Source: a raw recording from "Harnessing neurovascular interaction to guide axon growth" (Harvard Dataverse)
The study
The authors grow microvessels from human brain endothelial cells (hCMEC/D3, unlabelled) and GFP-labelled human brain pericytes in a collagen/hyaluronan hydrogel inside a microfluidic device, for use in spinal cord injury work. No neurons or axons are described in this assay.

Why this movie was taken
It is one of many recordings of a barrier assay, made at several stage positions per device, with or without thrombin. Here the file name indicates static culture (grown without flow), 1 µL/min perfusion and no thrombin; day 5 per the paper. 4-kDa FITC-dextran is perfused through the gel, outside the vessels. One confocal plane, 488 nm fluorescence in grey: GFP (bright cells) and dextran (diffuse) share the channel; cells or lumens that exclude dye would look dark. 61 frames, 59.9 s apart, 0 to 59.9 min; 0.82 µm/pixel, field about 630 µm wide. Time 0 is frame 1; perfusion onset is unrecorded. Fixed contrast, gamma 0.7, smoothed and not registered, so gel or focus drift can shift cells or take them out of the plane. The view changes abruptly at frame 57, inferred to be a sample or focus shift; horizontal seams are also artefacts. A field need not contain a lumen.

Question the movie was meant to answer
How does dextran fluorescence change over time in the gel, and does dye enter any vessel lumens in the plane?

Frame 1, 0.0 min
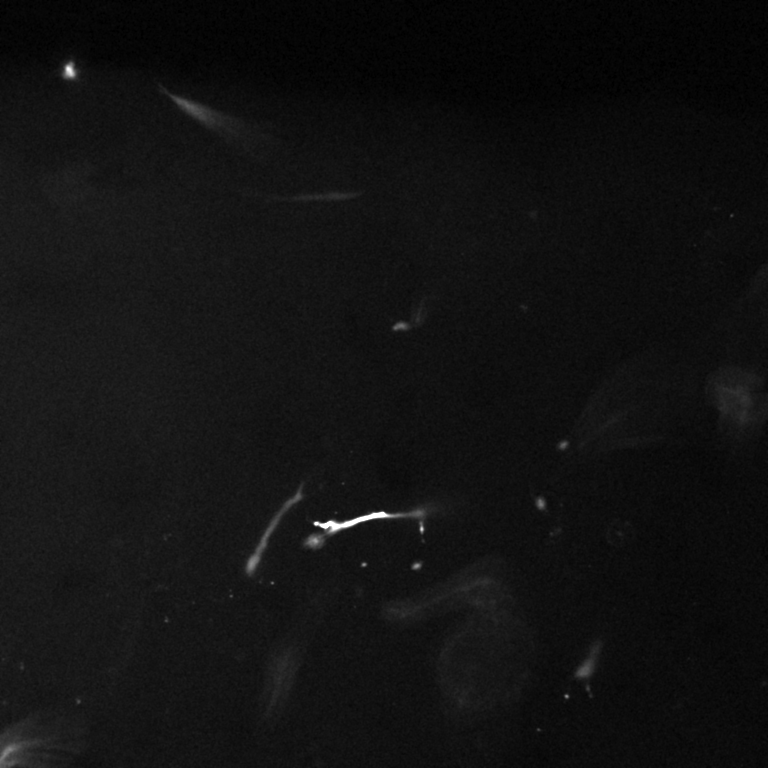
This culture models a brain microvessel wall. hCMEC/D3 endothelial cells can assemble into tubes in the collagen/hyaluronan gel, sealing their borders with tight and adherens junctions. Pericytes normally lie along such tubes, share basement membrane with them and help stabilise the barrier. Only the pericytes carry GFP, so the endothelium shows here only where it displaces dye. The 4-kDa dextran is small enough to move readily through hydrated gel by diffusion and slow flow. Because it is supplied outside the vessels, the test runs from gel to lumen: a tight tube should lag behind the gel, and a leaky one should follow it. The margin is narrow for these cells, since even well-sealed hCMEC/D3 monolayers pass 4-kDa dextran at about 0.0007 cm/min (PMC3623852), enough to fill a sealed 30-µm tube in a few minutes. Without thrombin, nothing is added to open the junctions.

At time 0 the gel holds little signal, a faint haze about twice as strong at the left as at the right. A patch next to one end of the brightest pericyte is already slightly darker than that haze, so some of the haze is probably dextran that a cell excludes. The pericytes are sparse and varied: one bright, slender cell and a dimmer neighbour extend processes, others fan out beyond the focal plane, and small compact bodies are probably rounded cells or fragments. The near-black strip along the upper margin may lie outside the gel or receive little dye. No lumen can be identified, and the faint rounded outline below the brightest pericyte is ambiguous, so barrier function cannot yet be judged.

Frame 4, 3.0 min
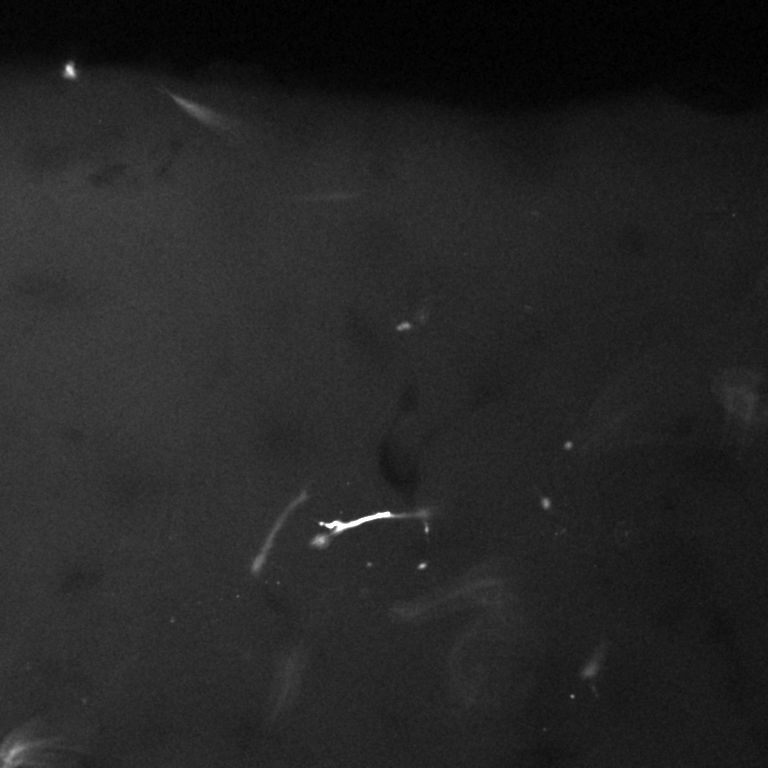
Dextran is now reaching this part of the gel: haze creeps up for two minutes, then rises sharply across the whole gel between 2 and 3 min, strongest on the left. In that same minute the gel interior is carried about 3-4 µm toward the dimmer right side, while a bright cell at the gel edge stays put. Gel strained while anchored at its margin explains this better than migration, and its timing suggests a push of perfusion fluid that both loads dye and drags the matrix. Diffusion alone would carry a 4-kDa dextran only about 100-200 µm in a minute, so interstitial flow, or dye arriving from above or below the plane, probably contributes.

Pericyte GFP does not rise with the haze, which argues against a simple gain in brightness. Dim pericytes instead stand out less from the gel, having lost roughly a fifth of their contrast in the first two minutes while the haze was still low; early bleaching is likely, though focus could contribute.

The incoming dye outlines structures that exclude it. The clearest is a curved dark body about 60 µm long and 30 µm wide, next to one end of the brightest pericyte. It could be a short endothelial tube or a cluster of unlabelled cells; one plane cannot tell which. Smaller, blurred dark patches are probably other cells. The rounded outline below that pericyte has not darkened, so it is not behaving like a dye-excluding lumen. The strip beyond the gel edge stays dark, supporting a boundary there.

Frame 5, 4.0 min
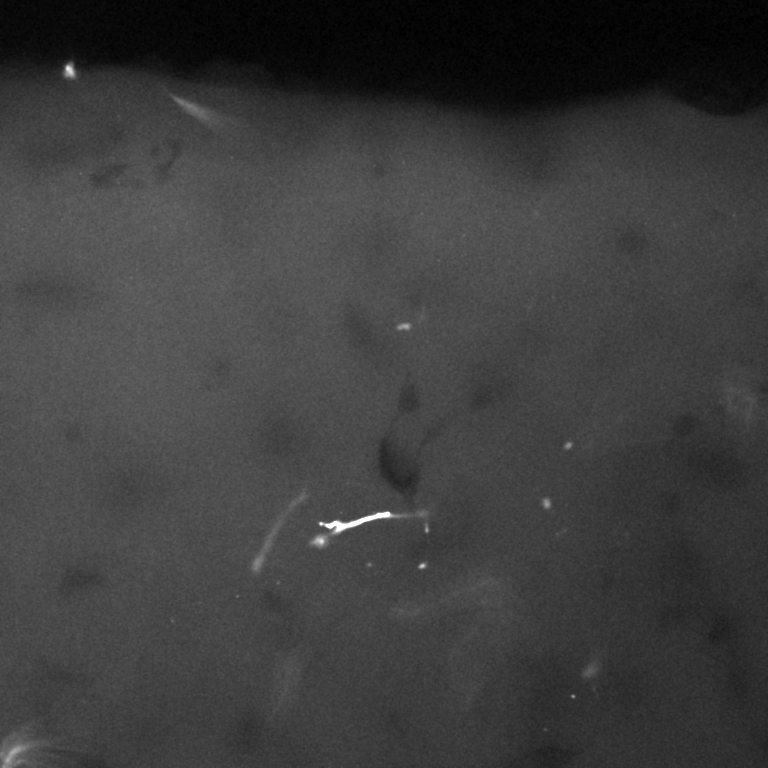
Dextran keeps loading the gel: the haze roughly doubles in this minute and spreads well to the right, leaving the lower right dimmest. This fits continued delivery from the left or upper left, though one plane cannot separate flow along the gel from dye arriving from other depths. In-focus pericytes hold their shape and position; the faint out-of-focus ones mostly sink into the rising background, so their fading need not mean GFP loss.

The unlabelled cells now show by exclusion. The curved body beside the brightest pericyte stays dark, with a smaller lobe above it and a thin arm reaching toward a neighbouring dark patch, and an irregular cluster sharpens near the upper-left gel edge. Between lobe and body, a pale gap is already about as bright as the gel. Small dextran would diffuse across an open space as narrow as the dark body within seconds, so membranes must be keeping it out there. The branching suggests linked endothelial cells, but solid cell bodies would look the same as a sealed lumen, so barrier tightness remains untested.

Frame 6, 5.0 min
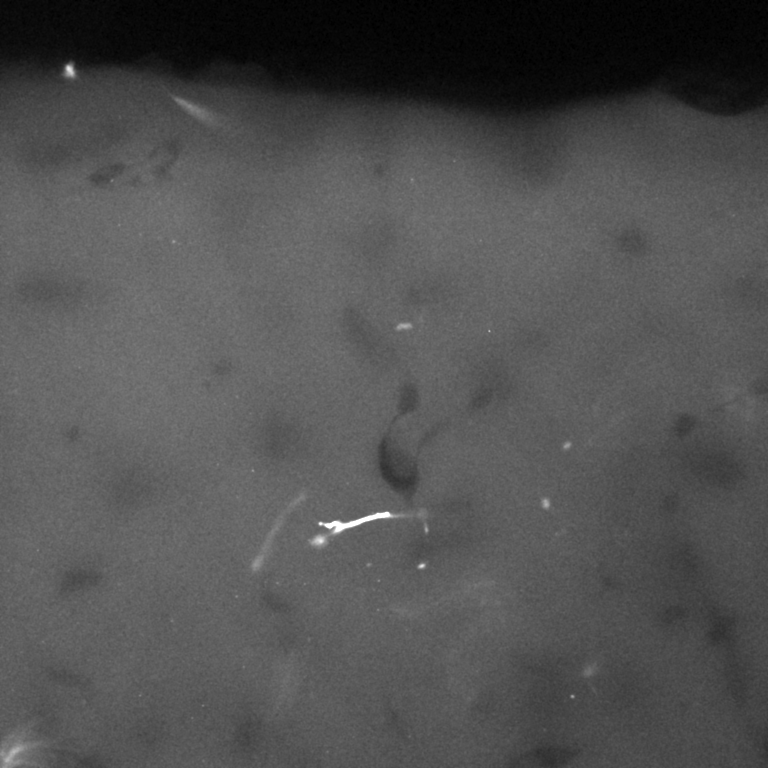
Dextran keeps loading the gel, and the right side is catching up, so the left-to-right difference is flattening. The lower right remains somewhat dimmer. This fits dye spreading into gel that was reached later, with supply still continuing. The strip beyond the gel edge stays near-black.

As the surrounding dye rises, more unlabelled cells show by exclusion, including a broken, elongated chain of dark patches toward the lower right that may be linked endothelial cells. The curved body beside the brightest pericyte keeps its lobe and arm. The upper part of its interior is as pale as the gel, while the lower part is still about a quarter darker than it. The pale part could be dye that has entered, or simply gel cupped by a curved cell, so it is not yet evidence of leak.

In-focus pericytes hold position and shape. The dimmer ones, including the faint pericyte near the right edge, stand out less against the gel because the dextran around them is catching up with their GFP; a slight focus shift may add to this, and nothing shows a cell moving.

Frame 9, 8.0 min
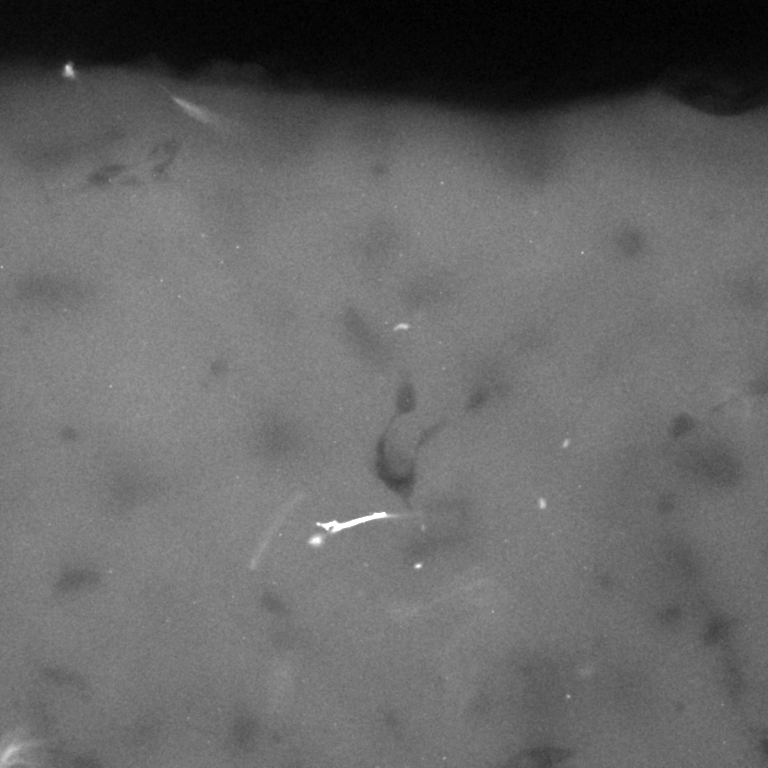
Dextran keeps loading the gel, but more slowly: the haze rises steadily by about a third to a half over these three minutes, without the near-doubling per minute seen earlier. The right side keeps filling, though the lower right still lags. Slower loading fits gel moving toward the supply concentration, but no plateau has been reached. The gel interior also slides back 2-3 µm toward where it began, while its edge stays fixed, as an elastic gel would when the initial push of fluid eases.

The unlabelled cells still exclude dye. Many dark patches lighten with the gel yet stay darker than it, as expected if dye above and below them adds haze. The curved body now looks more like a thin dark rim, thickest at its left and lower sides, around a paler centre. The upper part of that centre matches the gel, and the lower part is gaining on it. Dye may be filling a small lumen, but a cup-shaped cell partly enclosing gel would look the same, and a slight focus change as the gel relaxes could expose its centre. This weakens the earlier idea of a sealed or solid body, without proving leak.

The brightest pericyte keeps its main body, but its dim right-hand process and its slender neighbour both stand out less, mainly because the dextran around them is catching up with their GFP.

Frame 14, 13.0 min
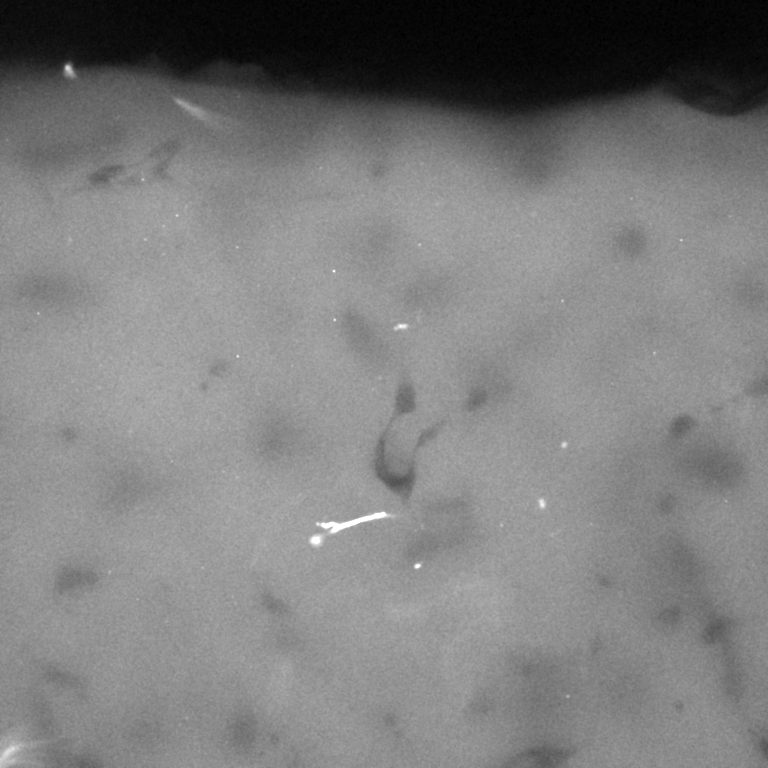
Dextran is still accumulating, but each minute now adds only a small step, and the lower right has nearly caught up with the left. Loading is slowing, though how far the gel is from the supply concentration cannot be read from this field. Gel along the dark upper boundary stays dimmer and does not gain on the interior, so nothing suggests dye is entering from that edge.

The unlabelled cells keep their shapes and still exclude dye after about ten minutes of exposure, as intact membranes should. The curved body remains a dark rim with its lobe and arm. The upper part of its centre matches the gel, as it has since dye arrived, while the lower part has risen to about four-fifths of it. That suits gel cupped by a cell or a lumen open to dye, with slight refocusing of the lower part; a sealed lumen is harder to support, but haze from other depths still prevents a verdict on leak.

The brightest pericyte holds its position. Its slender neighbour almost vanishes because the dextran now nearly equals its GFP, and two other pericytes have gone further: the thin one near the upper gel edge and the small one toward the lower right now look faintly darker than the gel. Pericytes exclude dye too, so once the gel outshines their GFP they turn into shadows. Bleaching could contribute; nothing shows a cell retracting.

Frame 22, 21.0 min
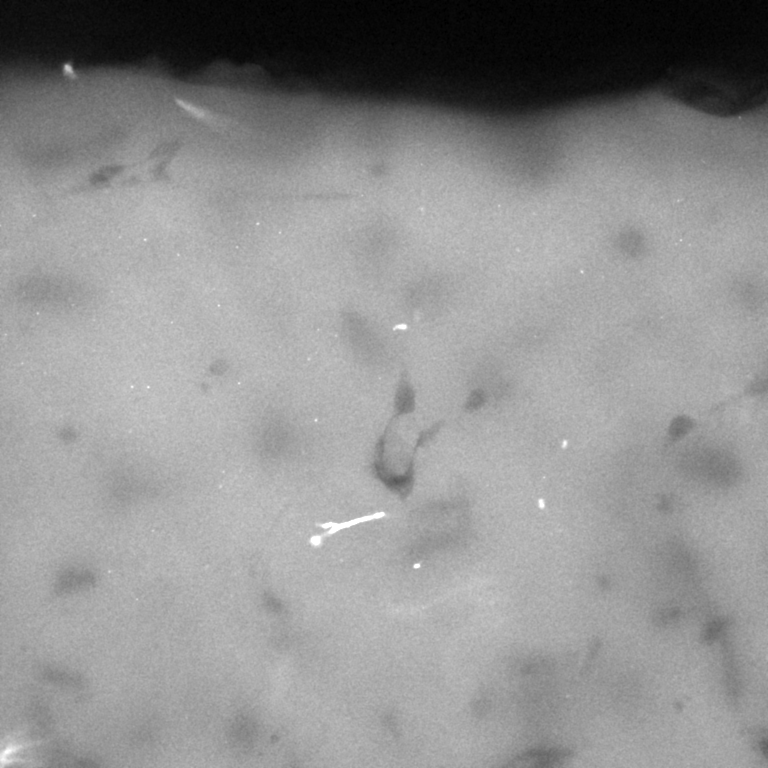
The gel is still taking up dextran, but more slowly: eight minutes add a fairly even rise of about a fifth, with no plateau yet. Gel beside the upper boundary remains dimmer.

The unlabelled cells still exclude dye after nearly twenty minutes of exposure, which argues against widespread membrane failure. The curved body keeps its dark rim, lobe and arm. The upper part of its centre rises exactly with the gel, and the lower part edges up to about 86% of it. Gel cupped by a cell, or a lumen open to dye, remains the better reading, so this says little about junction tightness.

The slender neighbour of the brightest pericyte now crosses from slightly brighter to slightly darker than the gel, at the same place and with the same curve. A straight, thin dark line roughly 75 µm long near the upper gel edge becomes clearer in the same way, lying where a dim GFP-positive pericyte lay at the start. These are almost certainly the same cells, now outshone by the dextran they exclude, rather than new processes. A fine dark strand joining dark patches at the right crosses the faint pericyte there, so its identity is open. Faint bright strands below the brightest pericyte also sharpen, probably through focus. That pericyte's body holds its position, while its right-hand process is now lost against the gel.

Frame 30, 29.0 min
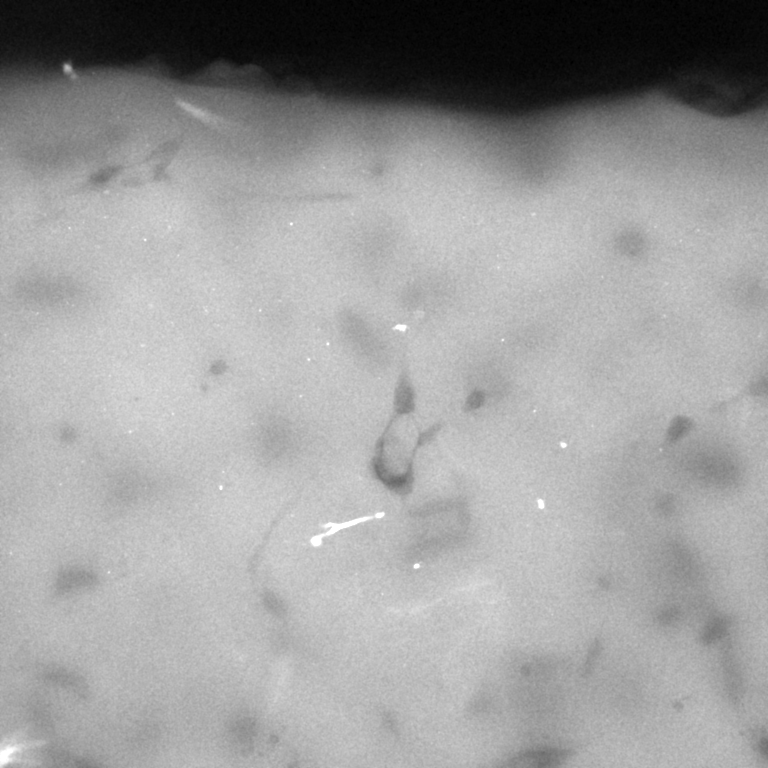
Dextran is still building up slowly in the gel: eight minutes add about 13%, at a nearly steady rate, so exchange with the supply continues without a clear plateau. Gel along the upper boundary stays dimmer.

The unlabelled cells still exclude dye, now nearly half an hour into the recording. To the left of the brightest pericyte, a fine dark arc about 80 µm long deepens, leading into a dark cell body below. It follows the path of the slender GFP-positive neighbour seen at the start, so it is that pericyte, now darker than the gel around it, and not an endothelial sprout. The brightest pericyte's dim right-hand process makes the same switch in this interval: a thin dark line now runs from the bright body toward the patch below the curved body. That patch, whose dark edges around a paler middle were already present, sharpens a little more; part of its upper edge may therefore be pericyte rather than endothelium.

The curved body's centre keeps a constant brightness relative to the gel inside its dark rim, so it adds no evidence about junction tightness. The body of the brightest pericyte holds its position.

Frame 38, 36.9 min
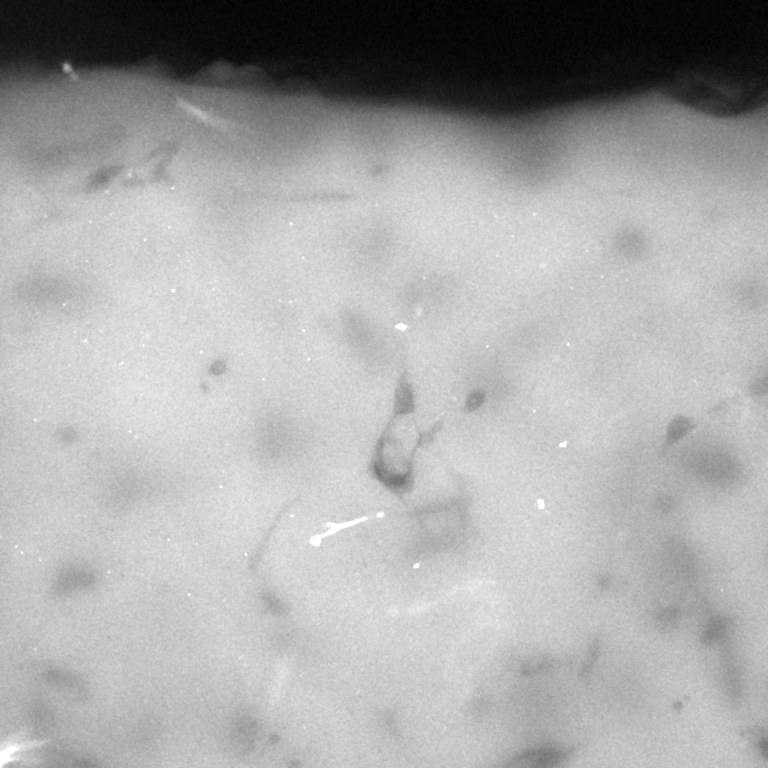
The gel gains about another 11% of dextran over these eight minutes, almost evenly minute by minute, and still reaches no plateau. A 4-kDa dextran should even out across tens of micrometres of open gel within a minute or so, so local diffusion is probably not what limits this slow, steady rise. More likely the source concentration, or dye deeper in the gel, is still climbing. By the same reasoning, the persistently dim margin is unlikely to be gel still waiting to fill; it may be thinner or sloping there, or losing dye across its edge.

The unlabelled cells continue to exclude dye and keep their positions. The curved body's rim persists, and a faint dark ridge partly interrupts its pale centre, perhaps a membrane fold or a cell surface entering focus. The patch below keeps its outline of dark edges. A fine dark strand, very faint until now, links the curved body's arm to that patch's upper corner a little more clearly.

The long arc darkens further without lengthening, as expected of a dim pericyte whose surroundings are still brightening. The brightest pericyte's right-hand process stays dark and reaches toward the patch. No enclosed space fills later than its surroundings in this interval, so leak remains untested.

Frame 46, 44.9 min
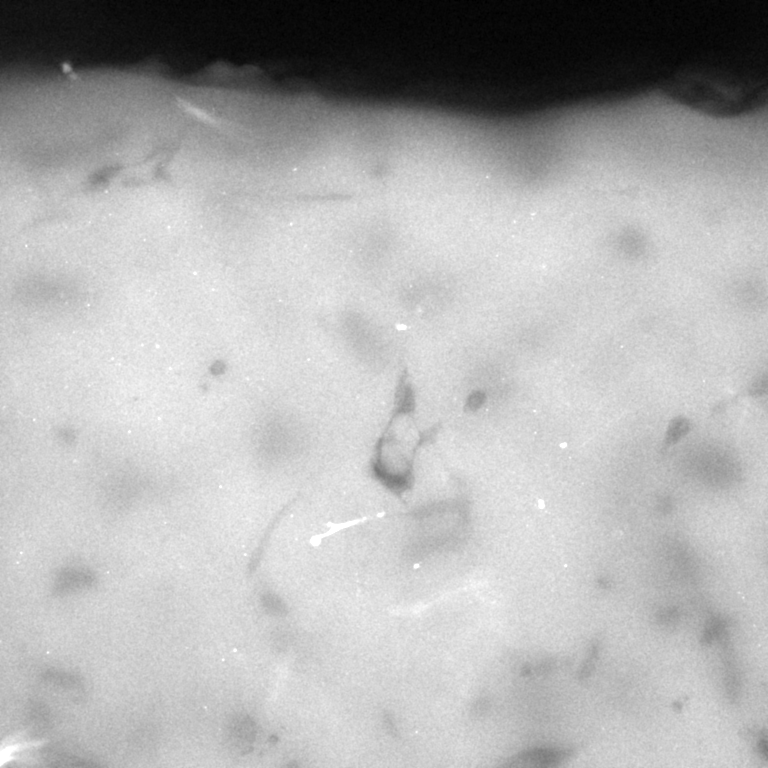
Dextran rises in the gel until about 42 min and then almost stops, for a total gain near 6% over these eight minutes. The change comes within about a minute, and another field of the same device levels off in that same minute. A gel drifting into balance would bend over gradually, so the supply itself more likely changed or became steady, although a shared illumination change cannot be excluded. The dim margin keeps its shape, which supports a lasting feature of the edge, such as thinner or sloping gel or a blurred object out of focus, rather than a front still advancing.

The unlabelled cells keep excluding dye and hold their positions. In the curved body, an incomplete dark ridge only a few percent darker than its surroundings separates two pale pockets; the upper is close to gel brightness and the lower about 15% dimmer. The ridge is probably a membrane fold or the border between two cells. Vacuoles filled with dye are possible, but the stable ratio of each pocket to the gel favours spaces open to it.

The patch below keeps a roughly closed dark outline about 50 µm across around a paler middle. This could be a vessel cut in section or gel ringed by cells, one side of it perhaps pericyte; without delayed filling, it does not test the barrier. The fine strand from the curved body's arm to this patch keeps strengthening slowly. The pericytes hold their positions.

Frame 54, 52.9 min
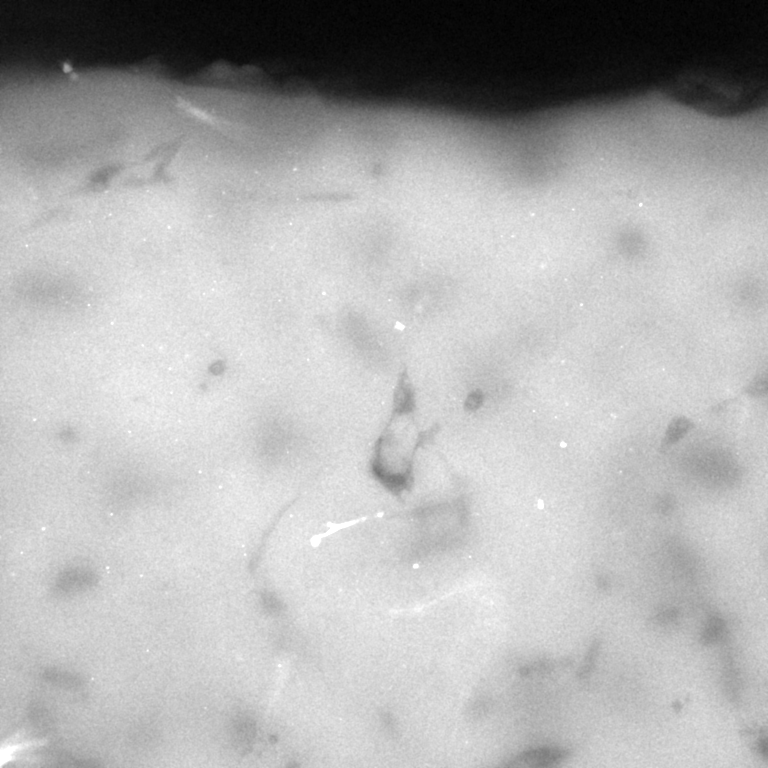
Dextran in the gel has stopped rising: across these eight minutes its level changes by no more than about 1%. Supply and gel are at least in step, though the sudden levelling around 42 min suggests that the supply changed rather than that the gel slowly filled up. The dim gel margin persists even so, which again favours a lasting feature of the edge over slow filling.

The unlabelled cells still exclude dye and stay in place. In the curved body, the dark ridge remains faint and incomplete, and the two pale pockets keep the same brightness relative to the gel. The outline of the patch below is also unchanged. Such constancy with the gel level steady means that no pocket is still filling or emptying. Near the upper-left gel edge, an arm of the cell cluster sharpens, as does a faint pericyte strand below the brightest pericyte, probably through slow focus drift rather than growth. The fine strand between the curved body's arm and the patch is a little clearer again. The dim pericytes stay darker than the gel at a constant depth, as expected if contrast with dextran makes them dark.

No enclosed space fills late, so junction tightness remains untested.

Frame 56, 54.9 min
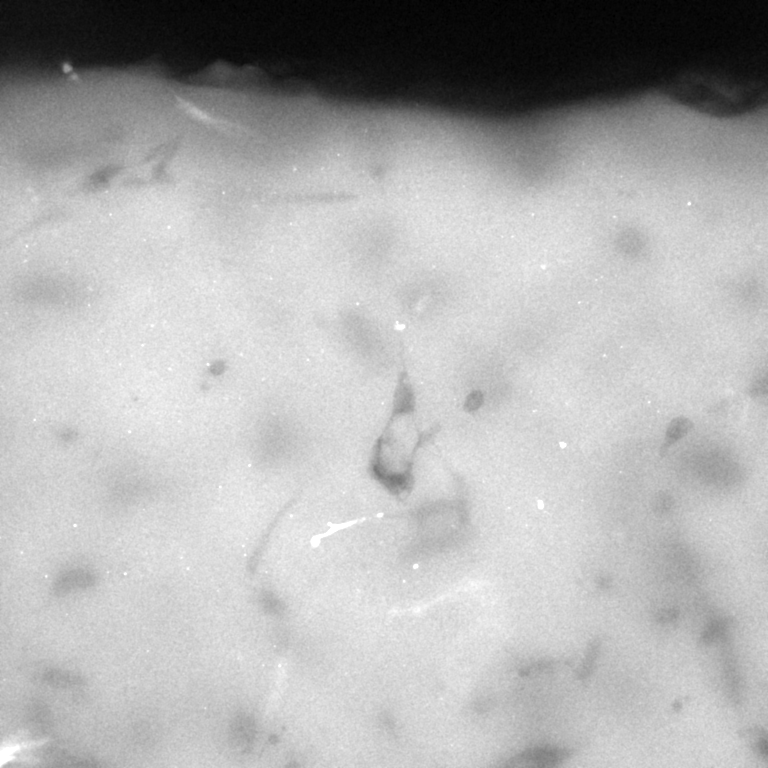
The gel's dextran stays level, with no rise visible over these two minutes. The unlabelled cells still exclude dye and keep their positions, and the pericytes are unchanged.

What the steady view shows best is how the cells connect. A fine dark strand runs from beside the curved body's arm to the upper corner of the patch below, and another thin process tapers from its upper lobe toward the small bright body above. Neither is new: both are essentially as dark as they were at 52.9 min, the end of a gradual strengthening that began tens of minutes earlier. So slow an emergence at a fixed place and length fits rising dye or focus drift revealing existing processes better than growth. If the link is real, the curved body and the patch may belong to one group of joined cells rather than separate ones, though strands that merely overlap in depth could look the same. A thin strand can also be a dim pericyte process, so darkness alone does not make it endothelial.

The curved body's upper pocket still matches the gel, so barrier tightness remains untested.

